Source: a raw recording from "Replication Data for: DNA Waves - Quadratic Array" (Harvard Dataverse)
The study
Cell-free polymer biophysics. Solutions of purified, fluorescently stained DNA are driven by pressure through a square array of fixed micropillars and filmed. DNA length (1 to about 166 kbp), concentration, buffer and pressure vary between recordings. No cells or enzymes are present.

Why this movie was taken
It is one condition of that series: phage lambda DNA (48.5 kbp), 50 ng/µL in 0.2x TE, nominally 2000 mbar. Grey is DNA-bound dye (YOYO-1 per the paper); brightness roughly follows local DNA amount and illumination. The regular dark lattice is pillars (pitch about 18 µm) and the dark side margins are walls. Single panel, widefield, 10x, mid-array (inferred from the file name), about 1.60 µm/pixel (inferred). 225 consecutive raw frames, 21.0 ms apart (exposure 19 ms), 17.81 to 22.52 s into a 40 s recording. When pressure was switched on or off, and the flow direction along the channel, are not recorded. Fluid can pass several pillars between frames, so apparent frame-to-frame motion may mislead. Single molecules are not resolved. Contrast is fixed within this movie (gamma 0.8) but not comparable with others. The excerpt was not chosen for its content and may be uneventful.

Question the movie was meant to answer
How is DNA fluorescence distributed across the pillar array under this driving pressure, and does that distribution change over time, and if so how?

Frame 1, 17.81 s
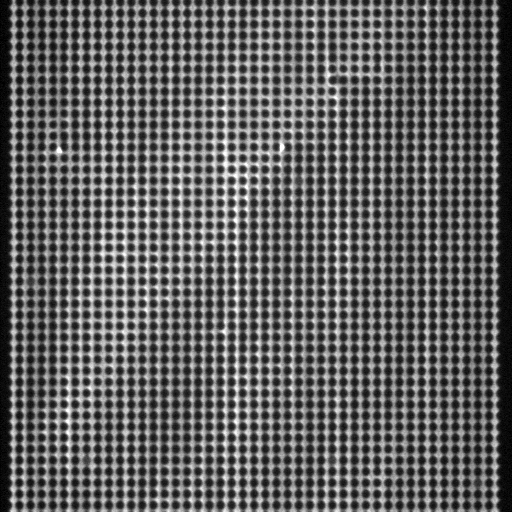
The system is a crowded solution of phage lambda DNA, a 48.5 kbp polymer about 16 µm long when fully extended, close to the pillar pitch, but loosely coiled at rest. At 50 ng/µL, neighbouring coils probably touch or overlap, and the low-salt buffer swells them further. Flow between pillars shears and stretches the coils, while entropy pulls them back. From other work, the stored tension makes such solutions viscoelastic, so flow can become unstable, and DNA concentration and stretching uneven, even with negligible inertia. The experiment asks whether this happens at 2000 mbar.

DNA already fills the array, but unevenly. Over much of it, the dye is strongest in lanes parallel to the side walls, probably the main flow paths, with weaker signal in the gaps between successive pillars. A broad oblique zone crossing many lanes differs: there DNA also brightens those gaps, outlining pillars on all sides. This could be a viscoelastic band where DNA is concentrated or flow is deflected sideways. A few intense spots touching pillars are probably trapped DNA or aggregates, and an irregular pillar site has a bright, distorted outline. Fixed defects or uneven illumination could contribute, and a single frame cannot show whether the band moves.

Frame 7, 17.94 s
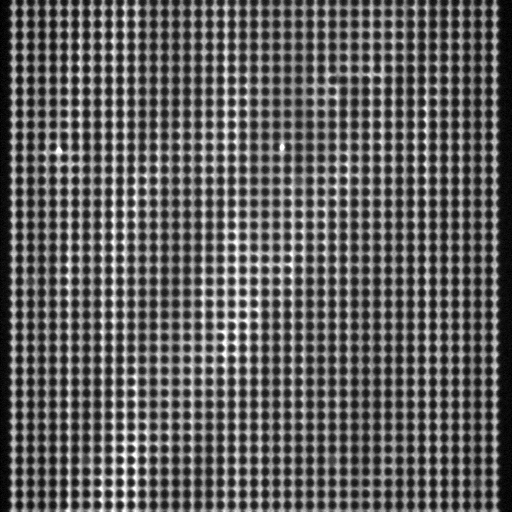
The dense DNA band is not fixed to the array: DNA is redistributing within 0.13 s. The original oblique zone breaks up and shifts along the lanes toward the end of the field with the irregular pillar site. A second oblique zone strengthens behind it and shifts the same way, with DNA-poorer lanes between. DNA now signals more weakly around the trapped spot that the first band had bordered. The spots and irregular pillar stay put, so illumination or defects alone cannot explain the bands.

This fits a travelling pattern rather than a static deposit. The zones advance about two pillar rows per frame, far less than their own length along a lane, so their direction is reliable. The fluid itself may move much faster and is not tracked here.

Dilute lambda coils relax in roughly 0.1 s in other work, and longer when crowded: 1.4 s was measured at 400 µg/mL in saltier buffer (PMC10893274). Coils here therefore probably cannot fully relax between pillars. Accumulated tension may then divert flow sideways and let DNA gather in the gaps before being swept out, though the frames do not show tension or flow directly.

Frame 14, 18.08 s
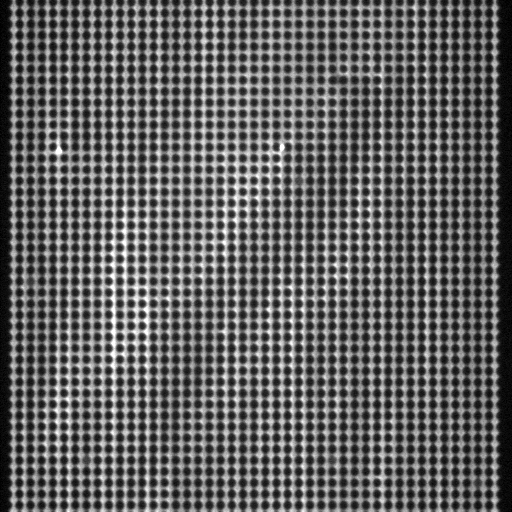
The DNA pattern keeps travelling as a wave, and the second oblique band is now the main one. It first joins into a nearly continuous diagonal across many lanes, then advances toward the irregular-pillar end and reaches the trapped spot. Its densest patches move about 10 to 13 pillar rows in 0.15 s in central lanes, roughly 1.2 to 1.5 mm/s, and somewhat less in lanes near the trapped spot, in similar steps from frame to frame. This is the pattern's speed, not necessarily the fluid's.

The band is asymmetric: DNA fills the gaps between pillars diffusely ahead of it, whereas its rear ends more abruptly in DNA-poor lanes. Behind that, DNA gathers into another, weaker oblique zone, so the bands recur. Probably, stretched, entangled coils build up tension and resist flow where DNA is dense, deflecting flow sideways, while less crowded solution passes more easily behind. The shared tilt suggests neighbouring lanes are coupled, with successive lanes slightly out of phase.

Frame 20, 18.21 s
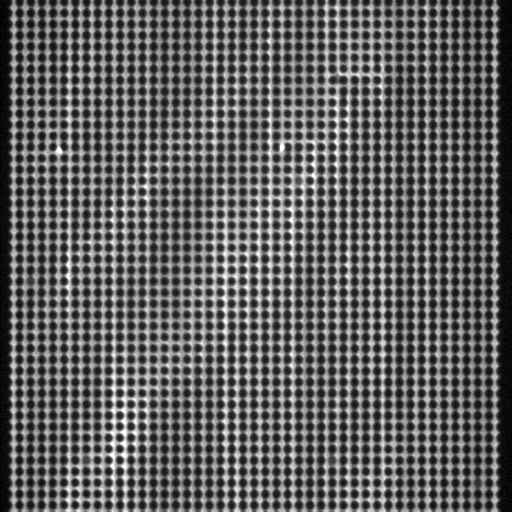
The DNA wave repeats: the weaker zone that was following becomes the new main band, while the old one advances and fades. By 18.21 s DNA fills the gaps between pillars along a long diagonal running past the trapped spot to the irregular pillar site, whose edge brightens as this denser DNA reaches it. A DNA-poor corridor, with signal mostly confined to the lanes, separates the two bands.

The leading band shifts about 11 rows in 0.13 s, roughly 1.6 mm/s. In a lane crossed by both bands, they lie roughly 20 rows (0.35 mm) apart, so a pillar there sees a band about 0.2 s after the last. That spacing, far beyond one coil or pitch, points to collective behaviour, probably stress building up and releasing across many lanes. Lanes near the wall on the irregular-pillar side change little, and those hard against the opposite wall also vary less than the interior, so the wave is not equally strong across the channel.

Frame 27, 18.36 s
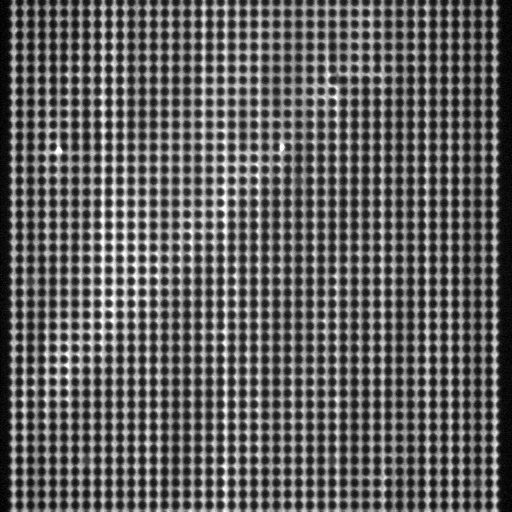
The DNA wave keeps moving toward the irregular-pillar end, but lanes no longer advance together, so the band is changing shape as well as travelling. Its densest DNA moves about 14 rows (roughly 1.7 mm/s) in lanes nearer the wall opposite the irregular pillar, but only about 9 rows in more central lanes, and it weakens near the trapped spot. The band therefore lies more nearly across the channel, with a stepped rear edge. Probably, differing resistance and stored tension let lanes slip relative to one another, although local filling and emptying could also change the apparent speed.

The leading band fades early, and denser DNA fills the DNA-poor corridor ahead of the main one. Behind it, DNA drains from the gaps around the trapped spot, and the irregular pillar's outline dims. One central lane stays DNA-rich well behind the front, perhaps a persistent flow path. No comparable following band has yet appeared; only faint patches do.

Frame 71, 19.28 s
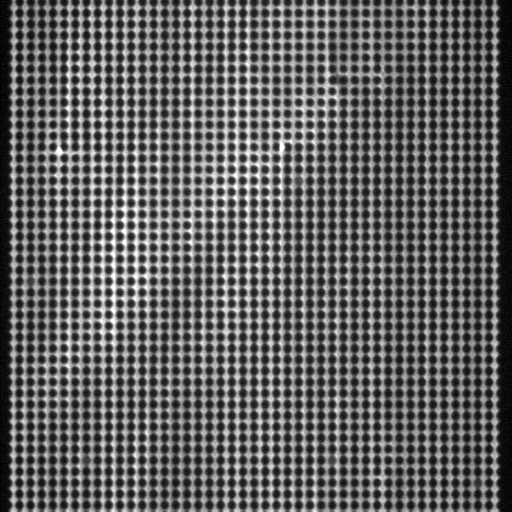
The DNA wave is recurring: bands cross the array, fade and are replaced, so the pattern renews itself rather than settling. Two diagonals come close together first. One spans the array by 18.57 s and reaches the trapped spot at about 18.65 s; a second assembles behind it, runs parallel some 15 rows back at 18.69 s, and reaches the spot about 0.2 s after the first. DNA then drains from much of the array by 18.95 s. It thickens again in separate patches, in central lanes first and in lanes nearer the opposite wall soon after. By 19.16 s these have joined into one broad diagonal, which advances 12 to 14 rows in 0.13 s (roughly 1.7 to 2.0 mm/s) in central and opposite-wall lanes, more slowly near the irregular pillar, and reaches the trapped spot. Neighbouring lanes therefore probably synchronize through shared stress and sideways flow, with a persistent phase lag.

This last band comes about 0.45 s after the close pair, so the rhythm is irregular, with quick followers and a longer lull. The front also reached lanes beyond the irregular pillar, while the outermost ones changed little. The central DNA-rich lane has faded and others now stand out, which argues against a fixed flow path.

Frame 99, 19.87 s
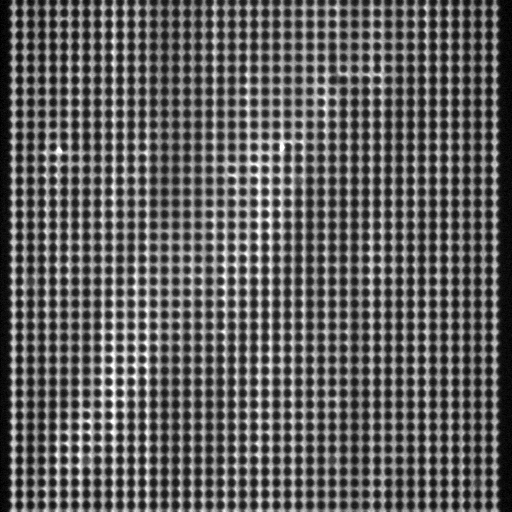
The DNA solution stays in its wave-forming state, but the rhythm is irregular. After the earlier diagonal breaks into separate patches, DNA gathers into a new one by 19.58 s, which reaches lanes beyond the irregular pillar and is densest near 19.68 s. By 19.77 s it is fading while another assembles behind it. This one now fills the gaps up to the trapped spot, only about 0.2 s after its predecessor was prominent, whereas that predecessor followed about 0.45 s after the band before it. Recurrence therefore has no fixed period.

The current band is steeper: its densest DNA in lanes nearer the opposite wall trails that near the trapped spot by roughly 15 rows, against about 9 at 19.28 s. A DNA-poor corridor lies ahead, between these regions. The shared tilt persists while the lag varies, which suggests lanes are only loosely coupled, probably through sideways flow and elastic stress. The outermost lanes on the irregular-pillar side still change little, and no lasting deposit builds up, so DNA is being redistributed rather than progressively trapped.

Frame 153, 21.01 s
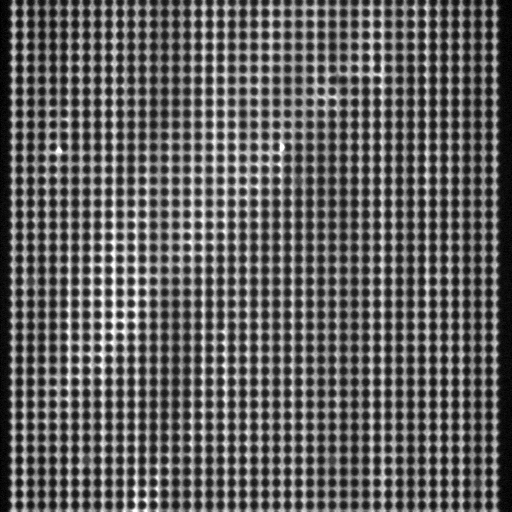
The DNA solution remains in the same wave-forming state more than a second later: bands still assemble, travel and fade without settling. The band at the trapped spot strengthens to 19.95 s, then breaks into patches. Two further diagonals follow as a close pair: around 20.31 to 20.37 s they run parallel, 17 to 18 rows (about 0.3 mm) apart, and the leader fades while the follower fills in as a continuous band by 20.46 s, about 0.2 s behind. That diagonal advances and breaks up by 20.59 s, and DNA then drains from lanes nearer the opposite wall while thickening diffusely in central lanes and those beyond the trapped spot. By 20.80 s it has gathered into separate zones, which merge into one broad diagonal and again reach the trapped spot by 21.01 s. That return takes about 0.5 s, so quick pairs and longer lulls alternate.

The densest DNA moves about 1.8 mm/s in central and opposite-wall lanes and 1.3 mm/s near the trapped spot. Its lag across lanes, roughly 13 rows, falls between earlier values. Probably stress builds where crowded coils stretch, then releases locally, with sideways flow re-coupling the lanes. A small dense patch already trails in the opposite-wall lanes. The trapped spots have not grown noticeably, and outermost lanes beyond the irregular pillar barely change, supporting redistribution over accumulation.

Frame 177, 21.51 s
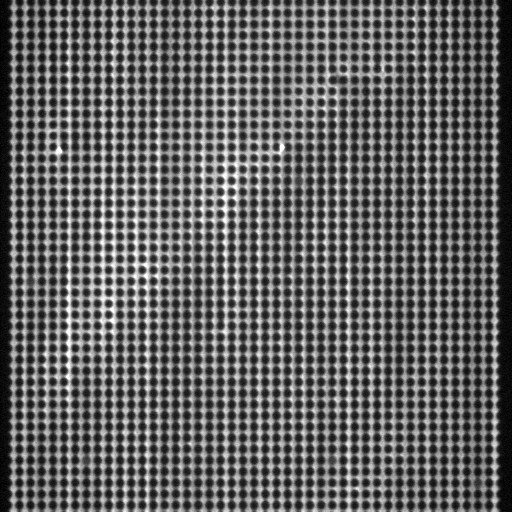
The DNA solution is still forming waves, and renewal is quicker than in the lull before 21.01 s: two further bands follow the one seen then. The small patch then trailing near the opposite wall becomes the lower end of a new diagonal that reaches the trapped spot by 21.17 s. DNA meanwhile thickens in lanes beyond that spot and farther back. By 21.26 s two oblique zones coexist, separated by a DNA-poor corridor; the leader fades and the follower spreads into the diagonal now at the trapped spot. Arrivals are thus about 0.2 and 0.34 s apart, against 0.5 s before.

Speed (roughly 1.7 to 1.8 mm/s in central and opposite-wall lanes, 1.4 to 1.5 near the trapped spot) and lag across lanes (about 15 rows) stay within earlier ranges, so band travel varies less than band initiation. Probably new bands start wherever crowded, stretched coils raise local resistance, and sideways coupling then sets the tilt. No clear follower is visible behind the current band, only DNA-rich lanes. The trapped spots are unchanged, again showing no net accumulation.

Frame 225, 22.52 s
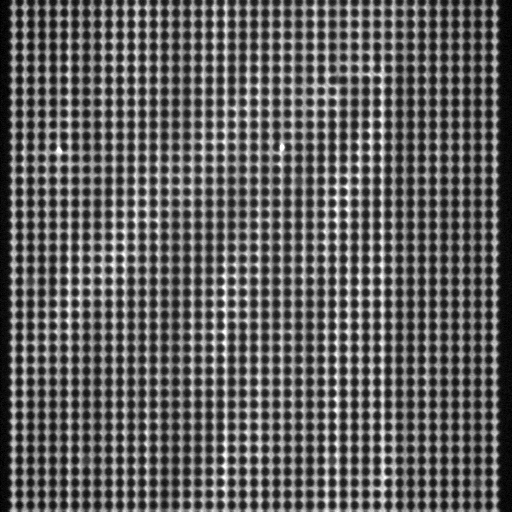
The DNA solution ends the recording excerpt still making waves: bands keep forming, travelling and fading, with no steady distribution reached. After the band at 21.51 s fades, DNA gathers in central and opposite-wall lanes into another strong diagonal by 21.70 s, which reaches the trapped spot near 21.8 s and breaks up. By 22.04 s a further broad diagonal replaces its remnants, then splits into patches. Around 22.25 to 22.31 s two diagonals run together, about 18 to 19 rows (0.33 mm) apart in lanes nearer the opposite wall. The leader fades and the follower fills in as a continuous band reaching the trapped spot, 0.2 to 0.25 s behind and again within the irregular range seen before.

Now this band has thinned and moved past the spot, leaving a DNA-poor corridor. Behind it, DNA thickens separately in central lanes and in those upstream of the irregular pillar, probably an unjoined successor. This again suggests that crowded, stretched coils resist flow locally before sideways coupling aligns lanes, though stress is not measured. Outer lanes on the irregular-pillar side change little and trapped spots have not grown, so the waves redistribute DNA rather than accumulate it.

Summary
Lambda DNA coils, crowded and probably overlapping, are stretched repeatedly as pressure drives them between pillars. If a coil cannot relax before the next pillar, tension probably accumulates, raises local resistance and pushes flow sideways, so DNA bunches into travelling bands. Neither tension nor flow was measured directly.

At 17.81 s, DNA already formed an oblique band filling gaps between successive pillars. By 18.08 s a second band had replaced it. Bands then kept assembling, travelling toward the irregular-pillar end and fading, on average at about 1.75 mm/s in central and opposite-wall lanes and 1.4 to 1.5 mm/s nearer the irregular pillar. At 18.36 s, neighbouring lanes advanced unequally and the band changed shape. About fifteen bands crossed the middle of the array in 4.7 s, often as close pairs about 0.2 s apart (near 18.7, 20.35 and 22.3 s) with longer gaps of up to about 0.5 s. At 22.52 s one band had passed the spot and DNA was thickening behind it. The system therefore stayed in fluctuating, wave-forming flow, with no lasting build-up. The bands moved, but stayed within one fixed oblique zone; lanes beside both walls changed least.

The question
DNA is distributed unevenly. Where it is sparse, signal is strongest in lanes along the channel; in bands, DNA also fills the gaps between pillars, which brighten relatively more than the lanes. The bands are oblique, span many lanes and change within tenths of a second, while the pillars and trapped spots stay put. The frames at 17.81, 18.08, 19.28, 21.01 and 22.52 s show this, and the kymograph shows DNA-rich and DNA-poor intervals alternating irregularly throughout.

The movie answers clearly that the distribution is uneven and changing, and that bands travel toward the irregular-pillar end. Bands move about two rows per frame against a spacing of roughly 20, so their direction is well sampled, and recordings of the same field at 1500 and 3000 mbar show the same direction with speed rising from about 1.3 to 3 mm/s. Fluid speed is not resolved, brightness is not calibrated concentration, and onset and cause lie outside the evidence.

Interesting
The major bands keep the same tilt, in the same zone, at 1500, 2000 and 3000 mbar. In other work with round pillars in square arrays, two mirrored tilts arise equally often (PMC10603618). Something fixed locally, such as the irregular pillar, the trapped material or field position, may therefore select one tilt here. The tilt is clear; its cause is not. Reversing the flow, using a defect-free array and comparing positions along the channel would separate these.

DNA fills the gaps between pillars as a band passes, then drains. In related arrays with triangular pillars, vortices between pillars abruptly accumulate DNA as a wave passes (PMC10603618), so transient eddies storing and releasing coils are plausible here. I am confident of the filling, moderately so of the eddies, which this movie cannot resolve. Tracer beads, faster imaging at higher magnification and sparsely labelled lambda DNA would test this and reveal coil stretching.

In the quiet lanes, brightness fluctuations cross the field toward the irregular-pillar end in only about two frames, on the order of 15 mm/s. If the fluid carries them, bands travel the same way but many times more slowly than the solution passing through them, as a traffic jam does. Confidence is low to moderate, since two frames resolve this poorly. Band speed also seems steadier than band timing, suggesting initiation is a local, variable event. Tracer beads at a higher frame rate, across pressures and DNA lengths, could show whether intervals scale with relaxation time.

